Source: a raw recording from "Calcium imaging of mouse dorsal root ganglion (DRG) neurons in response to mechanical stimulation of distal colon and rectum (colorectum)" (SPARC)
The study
The authors image thoracolumbar and lumbosacral ganglia (T12 to S1), still connected to the colorectum ex vivo, while stimulating the gut by distension, mucosal shear or chemicals, to characterise the sensitivity and location of colorectal sensory neurons.

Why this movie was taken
It is one of many routine recordings and was not chosen for its content. It shows the S1 ganglion of a female mouse, 15.5 weeks, saline group. The stimulus, read from the file name, is fluid flow along the colorectal lining; onset times are not recorded. VGLUT2 sensory neurons express GCaMP6f (brighter when calcium rises); only a small share of a ganglion's neurons serve the colon. Top: widefield fluorescence, reduced in size. Bottom: same field, aligned, showing rise over baseline relative to surroundings (black none, white 4%), lightly smoothed. It hides field-wide changes; focus shifts, movement or debris can light it up, and rings or crescents are probably dust. 175 frames, 0 to 34.8 s (about 0.2 s apart), one kept in 12, so brief events can be missed. Scale unknown; the record's pixel size and frame rate do not fit this file. "lyr2" is unexplained, possibly a focal layer.

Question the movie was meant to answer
Do any neurons in this ganglion change calcium during mucosal shear, and if so where and when?

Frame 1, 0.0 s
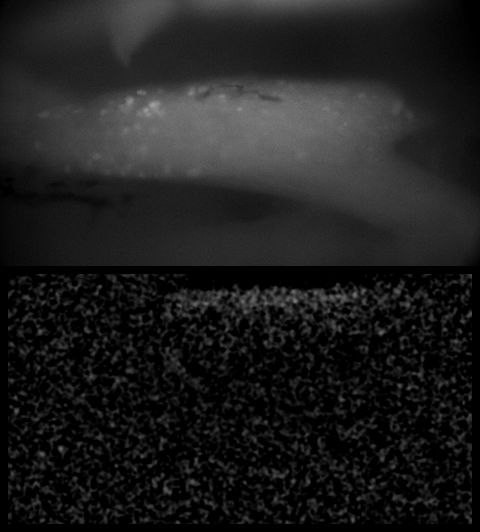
The S1 dorsal root ganglion holds the cell bodies of sensory neurons, each with one axon that splits into a branch to the periphery and a branch to the spinal cord. At this sacral level, the axons of colorectal neurons reach the gut mainly through the pelvic nerve. When flow shears the mucosa, mechanically gated channels in their endings can depolarise them, directly or after signals from epithelial cells. Spikes that travel back to the ganglion and invade the soma open voltage-gated calcium channels, and GCaMP6f brightens within a fraction of a second, then fades more slowly as calcium is cleared. Most neurons here serve skin, muscle or other pelvic organs, so even an effective stimulus should recruit only a scattered few.

For now the ganglion looks quiet. Rounded somata stand out along its margins and in a cluster toward one end, but their steady brightness probably reflects indicator level, resting calcium and depth, so it does not identify active cells. The rise map shows no soma-shaped signal, only fine noise across the ganglion. The stronger band lies over tissue outside the ganglion, so slight movement or a light change there is likelier than neuronal firing. Whether flow has begun is unknown.

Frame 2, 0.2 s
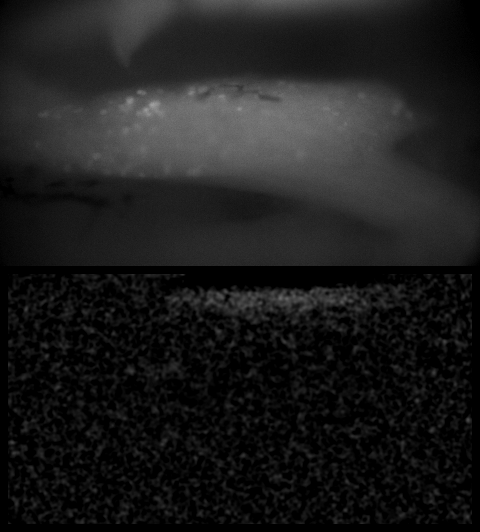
The ganglion's neurons stay at rest across this fifth of a second: no soma clearly rises above the fine noise, and the bright cluster toward one end holds its steady glow. GCaMP6f can report a burst of spikes within such an interval, so a strong volley from the gut reaching these cell bodies should have begun to show. Either the colorectal endings are not yet being sheared, or they are firing too little, or in neurons too deep, to lift somatic calcium visibly. In a well-focused soma even one spike should be detectable: in this kind of ex vivo preparation a single action potential usually raises GCaMP6f by more than 3% (PMC6513768). In a dim or deep cell, out-of-focus light from the rest of the ganglion could still dilute it below view.

The band over the tissue beyond the ganglion persists with no cell-sized structure, which still fits movement or a light change better than neuronal activity.

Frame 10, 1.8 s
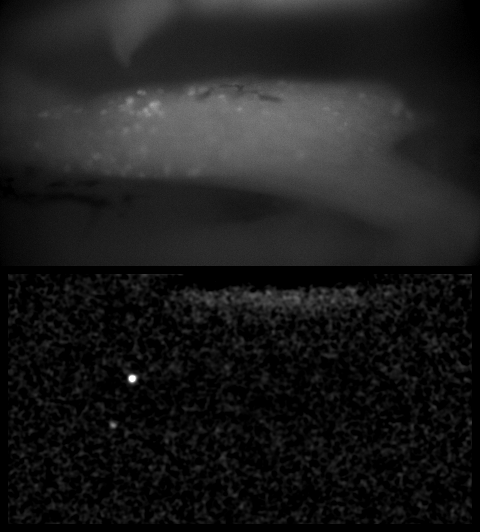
One sensory neuron at the edge of the bright somatic cluster has begun a calcium response. Its soma is barely above the noise at 0.8 s, clear at 1.0 s, and passes the 4% ceiling of the rise map; relative to nearby tissue its fluorescence is up by roughly 11 to 15% by 1.8 s. In this kind of preparation one action potential usually adds more than 3%, and spikes summate when they come faster than about one every two seconds (PMC6513768), so a climb lasting several tenths of a second suggests repeated spikes, each admitting calcium through voltage-gated channels faster than the cell clears it. Movement or a focus shift is unlikely, because the equally bright neighbours do not light up with it.

A second, weaker spot, toward the opposite margin of the ganglion, emerges at about the same time and is clearest at 1.8 s. It is probably another neuron firing less, or lying deeper. Near-simultaneous onset in two separated cells hints at a shared drive such as mucosal shear, but without the flow's onset time, spontaneous firing or input from another organ remains possible. The rest of the visible ganglion stays quiet, as expected of sparse recruitment.

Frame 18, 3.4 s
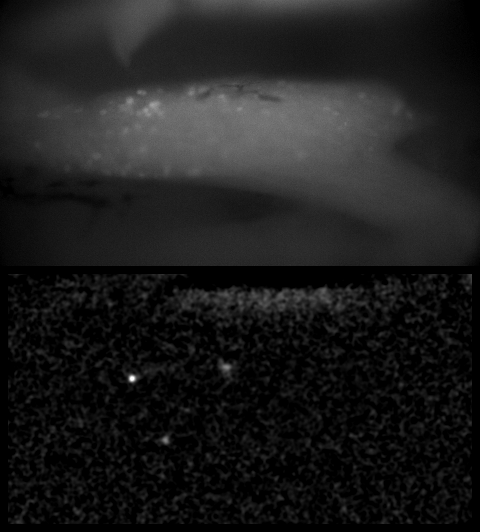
The first neuron is now clearing calcium faster than new spikes admit it. Its saturated spot shrinks steadily from about 2.4 s but still reaches the 4% ceiling at its centre, so firing has probably slowed or stopped while pumps and mitochondria remove calcium. The weaker cell beyond it peaks near 2.0 s and falls back into the noise by about 3.0 s, which fits one or a few spikes.

Two other sites join later. A small spot emerges at a soma on the opposite margin at 3.2 s and strengthens by 3.4 s, probably a neuron starting to fire. Another builds slowly from about 2.0 s beside the dark streaks on the ganglion's near margin. Its blurred shape suggests a deeper neuron; the ganglion holds still through these seconds, so sideways movement of those streaks is unlikely, though a slight focus change is not excluded.

This staggering weakens the case for one synchronous drive. Flow reaching receptive fields at different times, or endings with different thresholds, could explain it, but so could independent spontaneous firing.

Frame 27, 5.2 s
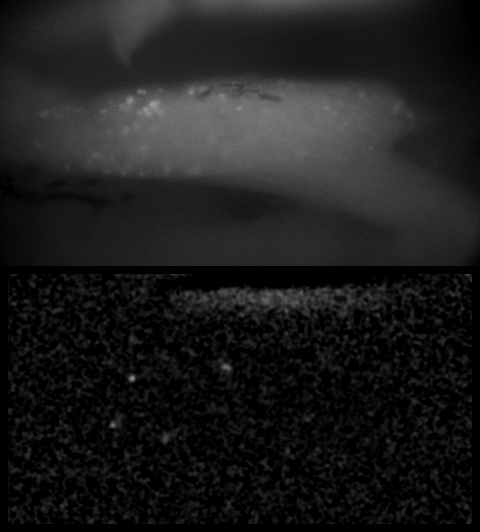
The first neuron is clearing its calcium, but not smoothly. Its soma dims to 3.6 s, regains a little until about 4.4 s, then falls well below the map's ceiling and is only a weak spot by 5.2 s. The small renewed rise suggests that a few more spikes arrived before pumps and buffers prevailed. The neuron on the opposite margin never strengthens beyond its 3.4 to 3.6 s level and fades unevenly, which fits a few spikes rather than sustained drive.

The weaker cell near that margin, which first brightened near 2 s, does so again at 3.6 to 4.0 s, vanishes by 4.8 s and returns at 5.2 s. Its first return comes while the ganglion lies still. Rises lasting about a second fit single spikes or short bursts, because GCaMP6f in these somata usually recovers within one to two seconds (PMC6513768).

At 5.2 s the whole ganglion shifts by about a quarter of a soma's width. In two other flow recordings from this dataset the ganglion also moves at about 5 s, so fluid may now be reaching the gut. The site beside the dark streaks weakens slightly, and no wider recruitment is visible yet.

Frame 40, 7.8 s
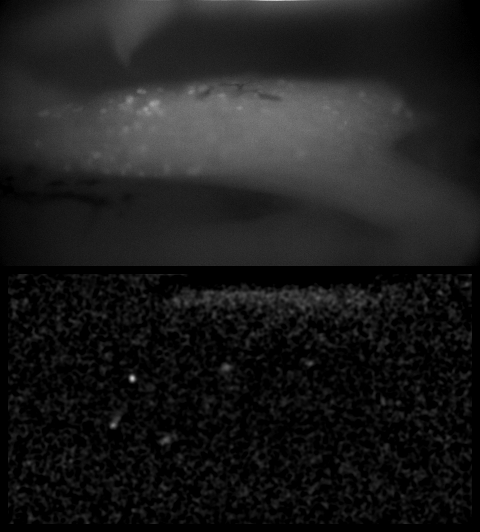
The first neuron fires again just after the ganglion shifts. The tissue settles into its new position by 5.4 to 5.6 s, and the soma brightens from 5.6 s, saturates the rise map by 6.0 s, stays there to about 7.0 s, then dims. This rise in one compact soma, while bright neighbours stay flat, probably reflects another train of spikes. If the shift marks the start of flow, shear could have triggered it, but the same cell burst near 1 s, before any shift, so ongoing firing explains both bursts as well. In another flow recording of this ganglion, three somata brighten together just after such a shift; here none does.

Farther along the ganglion, beyond the dark streaks, a small soma brightens at 7.0 s, peaks at about 7.2 s at roughly 6% above baseline and is falling by 7.8 s. A rise within half a second and a fall within about one fit one or a few spikes.

The weaker cell near the opposite margin grows to a peak near 6.4 s, falls and returns at 7.8 s, while the soma beside it flickers. The ganglion is steady after 5.6 s, so firing is likelier than movement, at least for the first of these.

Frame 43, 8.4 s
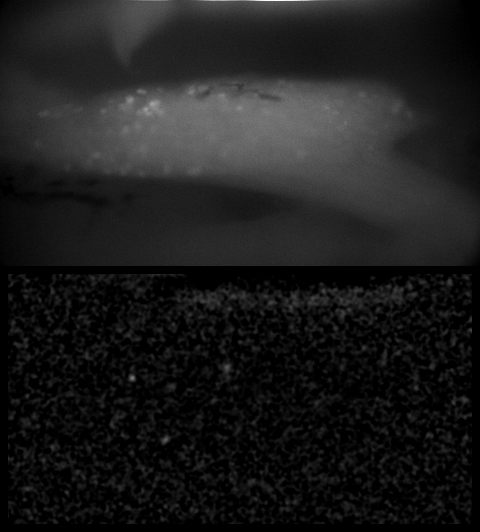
The first neuron is again clearing calcium, with no third burst so far: its soma falls in even steps below the map's ceiling and is a modest spot by 8.4 s. This second decline resembles the first, as expected if the same pumps and buffers restore calcium whenever firing slows. Because it began firing again before clearing fully last time, a falling signal means fewer spikes but does not prove silence.

The two sites toward the opposite margin now part ways. One, drawn out into a short streak, holds until 8.0 s, then nearly disappears by 8.4 s. The ganglion does not move in this interval, so a brief calcium rise in that soma, perhaps with a neighbour overlapping it, is likelier than displacement. The other stays weak but compact, keeping a low-firing neuron possible. The small soma farther along the ganglion has lost most of its signal by 8.0 s, completing a transient of little more than a second, and the site beside the dark streaks barely changes. A faint patch between the active sites comes and goes near noise level, so nothing here shows new recruitment.

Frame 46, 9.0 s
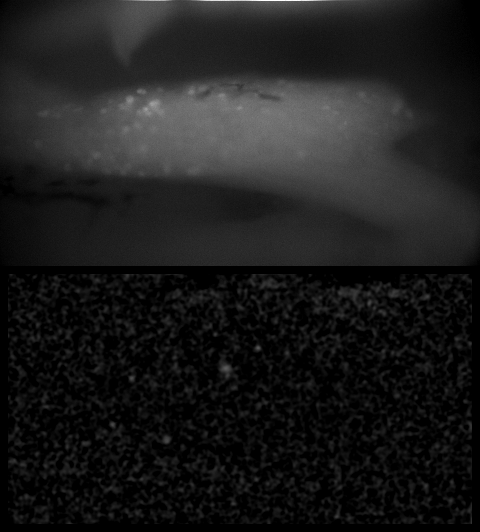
The first neuron has now almost returned to its resting calcium. Its soma keeps dimming until only a trace stands above the noise at 9.0 s, so the second burst has ended without a third, about two seconds after the signal left saturation. This supports firing in separate trains, with pumps and buffers clearing calcium in the pauses.

The compact soma on the opposite margin holds its weak signal to 8.8 s, then dims slightly. Occasional spikes could sustain such a level, but it remains close to noise.

Beside the dark streaks, the diffuse patch strengthens a little and a small new spot appears farther along the same margin, faint at 8.6 s and compact from 8.8 s. It could be a neuron firing a few spikes, but two changes flanking those streaks also fit slight tissue movement. The band outside the ganglion fades meanwhile, more evidence that it was not neuronal. No coordinated recruitment suggests a flow response.

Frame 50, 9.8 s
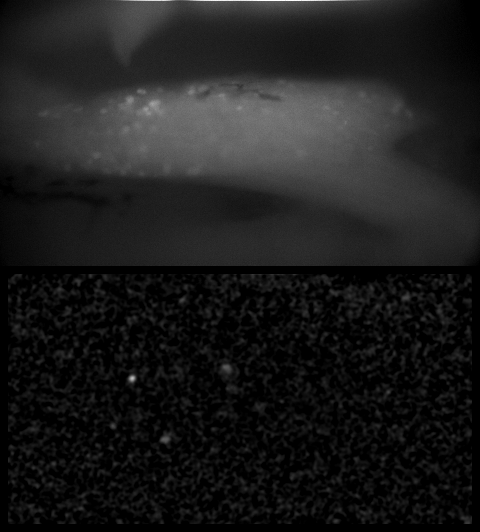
The first neuron starts a third burst. Its soma sinks into the noise at 9.2 s, is barely visible at 9.4 s, then brightens quickly through 9.6 and 9.8 s, as voltage-gated channels again admit calcium faster than the cell removes it. Onsets near 1.0, 5.5 and 9.5 s give intervals of a little over four seconds, so the firing is beginning to look rhythmic. An intrinsic oscillation of membrane potential or slow gut contractions could set that pace. Pulsatile flow is less likely as the sole cause, because the first burst preceded the tissue shift near 5.2 s that probably marks the start of flow; three bursts without a stimulus record cannot settle it.

On the opposite margin, the compact soma fades at 9.2 to 9.4 s and regains its weak level by 9.8 s, while a smaller spot nearby peaks around 9.2 to 9.4 s and fades. Their separate timing argues against one common movement, but both remain weak. The small spot farther along the near margin vanishes by 9.4 s, too briefly to establish firing, while the patch beside the streaks persists. No other neuron clearly joins this burst.

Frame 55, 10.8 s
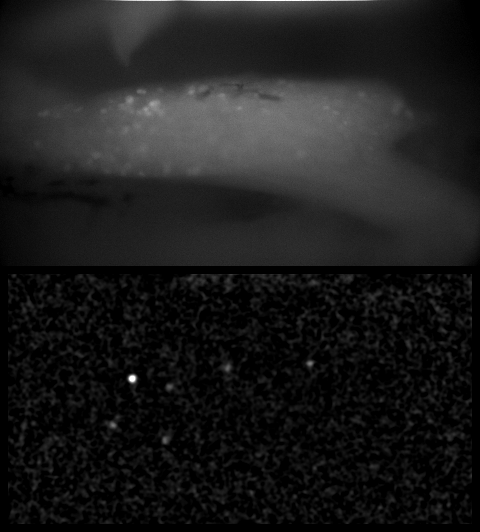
The first neuron's third burst builds in two steps: its calcium nearly pauses around the 9.8 s level through 10.0 s, then climbs past the map's ceiling by 10.4 to 10.6 s and is still high at 10.8 s. Firing probably slackened, with entry and clearance briefly balanced, before a denser train of spikes tipped the balance toward entry.

The small soma beyond the dark streaks, active near 7.2 s, fires again. Its compact signal appears at 10.0 s, peaks at 10.2 to 10.4 s at nearly 8% above baseline and is fading by 10.8 s. Two alike transients about three seconds apart in one place, with the ganglion steady, fit a neuron firing one or a few spikes each time, since a single spike in this kind of preparation usually gives more than 3% and fades within one to two seconds (PMC6513768).

On the opposite margin, the smaller spot returns from 10.4 s, while the compact soma weakens and recovers at 10.6 s. The blurred site beside the streaks brightens briefly near 10.4 s. A faint spot beside the cluster at 10.8 s is too new to interpret. More sites are active together, but their staggered onsets still do not establish a common flow response.

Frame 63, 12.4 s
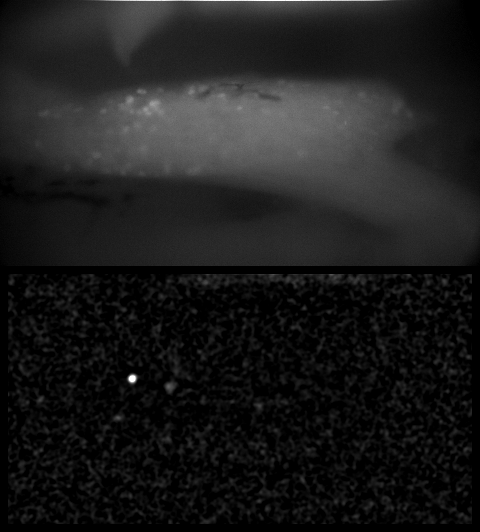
The first neuron sustains its third burst: its soma stays above the map's ceiling from 10.4 s through 12.4 s without shrinking, whereas the first burst was shrinking within about a second and the second left saturation after a little over one. The underlying fluorescence does not fall either, holding at or slightly above its 10.8 s level, so continued spiking is probably still letting in calcium at least as fast as pumps remove it. The bursts thus vary in length, which weakens a fixed rhythm and would also suit a drive of changing strength.

Other sites do not follow it. The cell beyond the dark streaks falls almost to the noise by about 11.6 s, consistent with clearance after one or a few spikes, and the blurred site beside the streaks, lit since about 2 s, fades by about 11.6 s too. The compact soma on the opposite margin is nearly lost by 12.4 s. The spot beside the cluster peaks near 11.2 s, dims around 11.6 to 11.8 s, then returns irregular; the ganglion is not moving, so a neuron starting to fire intermittently is the likelier reading. A faint mid-ganglion patch from 11.8 s matches no clear soma. Sustained activity in one cell still does not establish a flow response.

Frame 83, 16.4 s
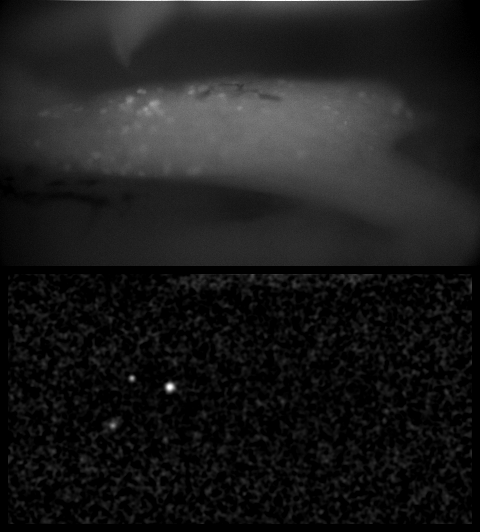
A second neuron, beside the bright cluster, now builds up calcium while the first winds down. Its signal grows from a weak, irregular patch at 12.4 s into a compact spot, with only a slight dip at 13.8 s, and comes close to the 4% ceiling by 16.4 s. Movement is unlikely, because the ganglion is steady and nearby bright somata show no matching change. A climb over about four seconds, far slower than the first neuron's onsets, suggests sparser but sustained or quickening spiking, each spike adding calcium before the last is cleared.

The first neuron's third burst ends after more than four seconds of saturation: its soma shrinks from about 15.0 s and is modest by 16.4 s, so clearance again outpaces entry. The opposite trends in two close neighbours argue against a simple shared drive, though colorectal endings with different thresholds or adaptation could still produce them.

Toward the opposite margin, the smaller soma rises to about 13.2 s, nearly vanishes by 14.2 s, rises again to about 15.4 s and, after a dip, is climbing once more at 16.4 s. Repeated rises of one to two seconds without tissue movement fit intermittent spikes in one neuron.

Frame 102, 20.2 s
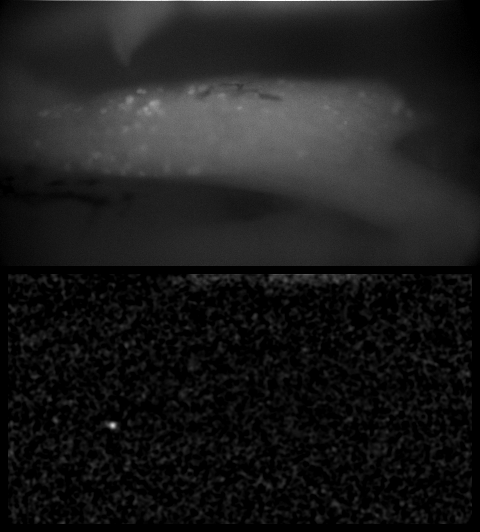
The neuron beside the bright cluster stops building calcium almost at once: its soma starts to dim after 16.4 s, has lost most of its signal by 17.6 s and, after a slight rebound near 18.2 s, fades close to the noise by 19.6 s. Since it falls much faster than it rose, the slow climb probably reflected continued spiking rather than poor clearance, and firing then dropped sharply.

The first neuron returns to the noise by 17.6 s and, unlike after its earlier bursts, shows no new onset by 20.2 s. This further weakens a fixed rhythm; the longer third burst may have left a deeper afterhyperpolarisation, or its drive may have ended.

Toward the opposite margin, one small soma keeps pulsing: it brightens near 16.6, 17.6 and 18.6 s and most strongly at 20.0 s, falling to about half that or less between. The ganglion does not shift with these pulses and neighbouring somata do not share them, so a neuron firing single spikes or short bursts is the best reading. The compact soma along the same margin, weakly lit from the start, goes dark after about 18 s. Activity thus differs from cell to cell rather than rising together, so a flow response remains unproven.

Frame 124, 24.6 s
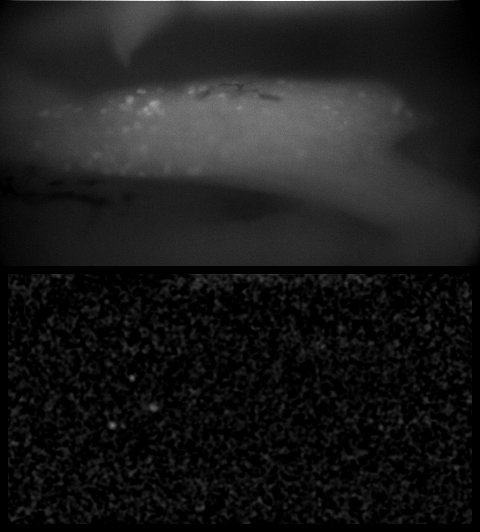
The ganglion grows quieter, then three somata brighten within about a second, among them the first neuron. Toward the opposite margin, the small soma that was bright at 20.2 s keeps pulsing: it is weak at 21.0 s, back at 21.4 to 21.6 s, gone at 22.4 s, weakly present near 23.4 s and back by 24.4 to 24.6 s. GCaMP6f in these somata usually recovers from a spike within one to two seconds (PMC6513768), and the ganglion holds its position throughout, so sparse spikes explain this pattern better than movement. Near the ganglion's end, a small soma also rises weakly, most clearly at 21.6 s, and fades by about 22.4 s.

The first neuron, silent since about 18 s, lights up again at 24.6 s at the same spot by the bright cluster, far more weakly than in its earlier bursts, so it has probably fired only a few spikes. Another site deeper in the ganglion begins to rise at about 24.2 s. Three onsets so close could reflect a shared drive from the gut, or chance among neurons that fire irregularly; a tissue shift is not seen. A single coincidence cannot separate the first two.

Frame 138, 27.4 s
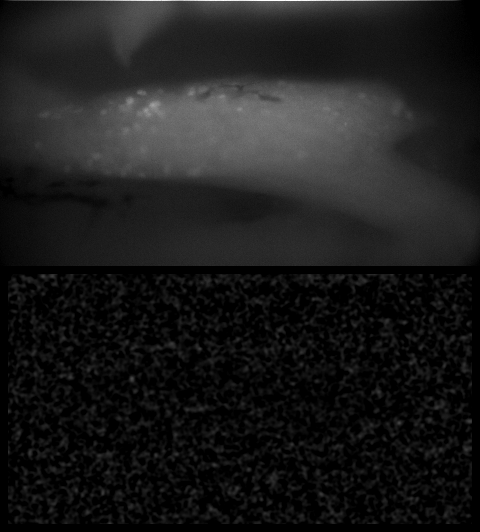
The first neuron fires a second weak event, and then the whole ganglion shifts back. Its 24.6 s signal peaks at 24.8 s and is in the noise by about 25.6 s; it rises again from 26.4 s, peaks at 26.8 s and is a small spot at 27.4 s. Transients of about one second and roughly 5% above baseline fit one or a few spikes, where its earlier bursts summed many.

The site deeper in the ganglion holds a weak signal to about 25.8 s, then sinks toward the noise by 26.4 s, as expected if a few spikes stop and pumps clear the calcium. The pulsing soma toward the opposite margin falls silent by 25.4 s. The three sites active at 24.6 s thus follow separate courses, which argues against one common drive.

At 27.2 s the ganglion moves back almost to the position it held before 5.2 s. The ganglia in two other flow recordings also return at about 26.5 to 27.4 s, so this probably marks the end of flow, after some 22 s. The first neuron's last rise began before this shift, and no soma goes dark in step with it, as a cell driven throughout by shear should.

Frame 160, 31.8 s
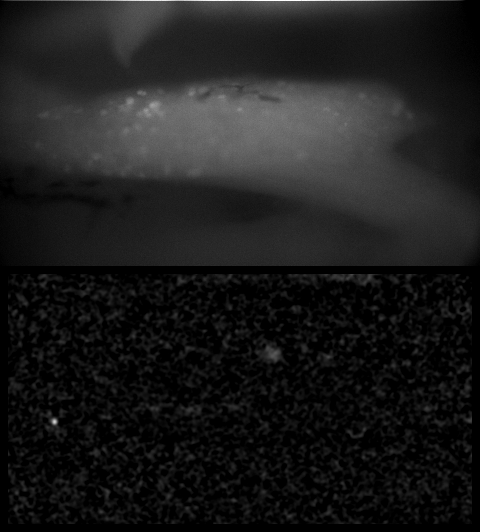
A neuron near the ganglion's end, beyond the bright cluster, is accumulating calcium. Its compact signal appears at about 28.8 s, steps up near 30.0 s, dips, then climbs strongly from 31.0 to 31.8 s, while its surroundings stay flat. A climb over about three seconds suggests sustained or quickening spikes, each admitting calcium before the last load is cleared. It starts more than a second after the ganglion shifted back at 27.2 s and grows while the tissue stays put, so displacement does not explain it. If that shift marks the end of flow, this cell fires after the shear rather than during it.

The first neuron has another weak event, peaking at 28.8 to 29.0 s and back in the noise by about 29.8 s. It resembles the two before the shift, so a few spikes again fit, and it shows that this cell does not need flow to fire.

Beside the dark streaks, a broad patch appears with the shift and persists, while faint crescents appear mid-ganglion. Both track the tissue's position, so they are probably the edges of streaks and dust rather than calcium. Recruitment remains too sparse and staggered to attribute to flow.

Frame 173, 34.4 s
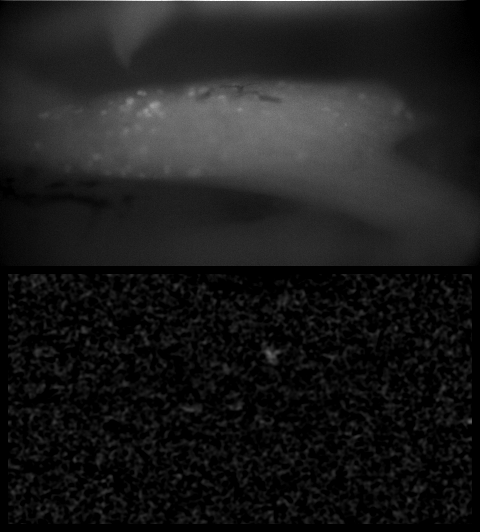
The neuron near the ganglion's end stops gaining calcium and clears it. Its compact signal is still strong at 32.2 s, holds a slightly lower level through 33.2 s, dims at 33.6 s, is weaker at 34.0 s and is close to the noise by 34.4 s. The brief plateau suggests that spikes continued for a while, nearly balancing pumps and buffers, before entry dropped. A rise of about three seconds and a fall of about two, confined to one spot with flat surroundings and no tissue movement, make a single modest burst the best reading.

The patch beside the dark streaks persists with a changing outline, still fitting the tissue's altered position, and the faint crescents mid-ganglion are probably dust. The first neuron, last seen firing weakly near 29 s, stays silent. As the recording nears its end, a few neurons have probably fired, each on its own schedule. This latest one rose only after the ganglion had shifted back, probably after flow ended, so spontaneous firing or a delayed effect suits it better than direct shear.

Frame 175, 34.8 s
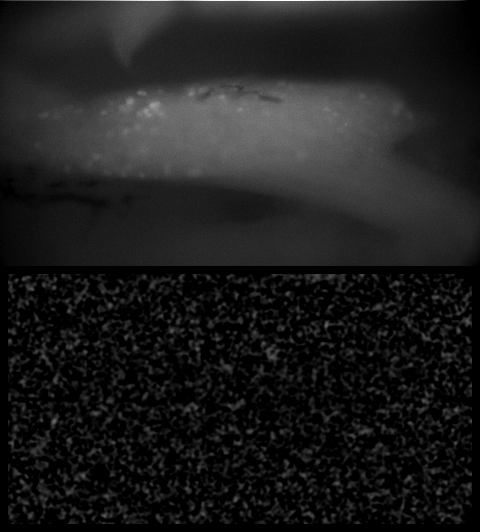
The ganglion ends the recording near rest: neither the first neuron nor the one beyond the dark streaks fires again visibly, and a hint of signal near the ganglion's end in the last frame cannot be trusted, because fine noise coarsens across the whole map there. The patch beside the dark streaks holds through 34.6 s and weakens at 34.8 s, which may be the same imaging effect.

Over 35 s, the clearest activity came from the first neuron, with three bursts between about 1 and 17 s and three weak events between 24 and 30 s. The soma beyond the dark streaks gave two brief transients near 7.2 and 10.3 s, a small soma toward the opposite margin pulsed irregularly until about 25 s, and the neurons beside the bright cluster and near the ganglion's end each rose slowly once. Some neurons therefore do change calcium, sparsely and at different times. The ganglion's shifts at 5.2 and 27.2 s probably bracket the flow, and no soma brightened at the first and stayed lit until the second. Ongoing firing or input from other organs explains most of this activity; an occasional contribution from shear, such as the first neuron's second burst, cannot be excluded without the flow record and repeated trials.

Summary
S1 sensory neurons relay signals from the periphery to the spinal cord. When spikes invade a soma, calcium enters through voltage-gated channels and GCaMP6f brightens; pumps and buffers then restore rest. Over 35 s a few scattered cells responded, each on its own schedule. The first neuron, at the edge of the bright cluster, burst from about 1.0, 5.5 and 9.5 s, rising well over 10%, cleared its third burst by 17.6 s, and fired weakly near 24.8, 26.8 and 29 s. A soma beyond the dark streaks gave two one-second transients near 7.2 and 10.3 s. A small soma toward the opposite margin pulsed irregularly until about 25 s. A neuron beside the cluster flickered from 10.6 s, rose over about 12.4 to 16.4 s and cleared by 19.6 s. Another, near the ganglion's end, rose and fell between about 28.6 and 34.4 s.

The whole ganglion shifted at 5.2 s and back at 27.2 s. Two other flow recordings, one from another mouse, shift at nearly the same times, so flow probably ran between.

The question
Some neurons do change calcium: certainly the first, and probably the four others above. Whether shear caused it is only partly answerable, because flow timing is inferred from movement. No soma lit up at the first shift and stayed lit until the second. In another flow recording of this ganglion, three somata brightened from about 5.6 s, and two stayed lit until about 27.4 s; here two of those three sites are flat, and the third, on the opposite margin, flickers weakly from before the shift. The first neuron's second burst follows the shift within half a second, but it also fired before and after the likely flow, and out of step with the pressure steps in a distension recording. Most activity therefore looks ongoing rather than evoked by shear. The broad late patch beside the streaks tracks tissue position and is not counted.

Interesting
1. The first neuron bursts about 4.3 s apart, then long, then weakly. Intrinsic oscillation, or contractions of the gut or another pelvic organ, could cause this. I am confident of the bursts, but not of a rhythm. Logging flow and colonic pressure, then silencing the pelvic nerve, would separate peripheral drive from firing within the ganglion.

2. Cells that follow flow in one recording do not in this one, although a distension recording with this movie's layer label lights two of them. Weaker flow, adaptation or desensitised mucosal endings could explain this; sheared epithelium releases serotonin for many seconds (PMC6340920), which might fatigue them. Confidence is moderate for the difference, low for the cause, since focus may differ. Repeated timed shear at one focus, with and without serotonin-receptor block, would test it.

3. Neighbours stay flat while the first neuron saturates, and the second rises as the first falls. Coupling through satellite glia, which increases after colonic inflammation (PMC4602093), may therefore be weak in this saline mouse. Confidence is low, since small signals could be missed. Stimulating single cells with and without gap-junction blockers, in saline and inflamed mice, would test it.

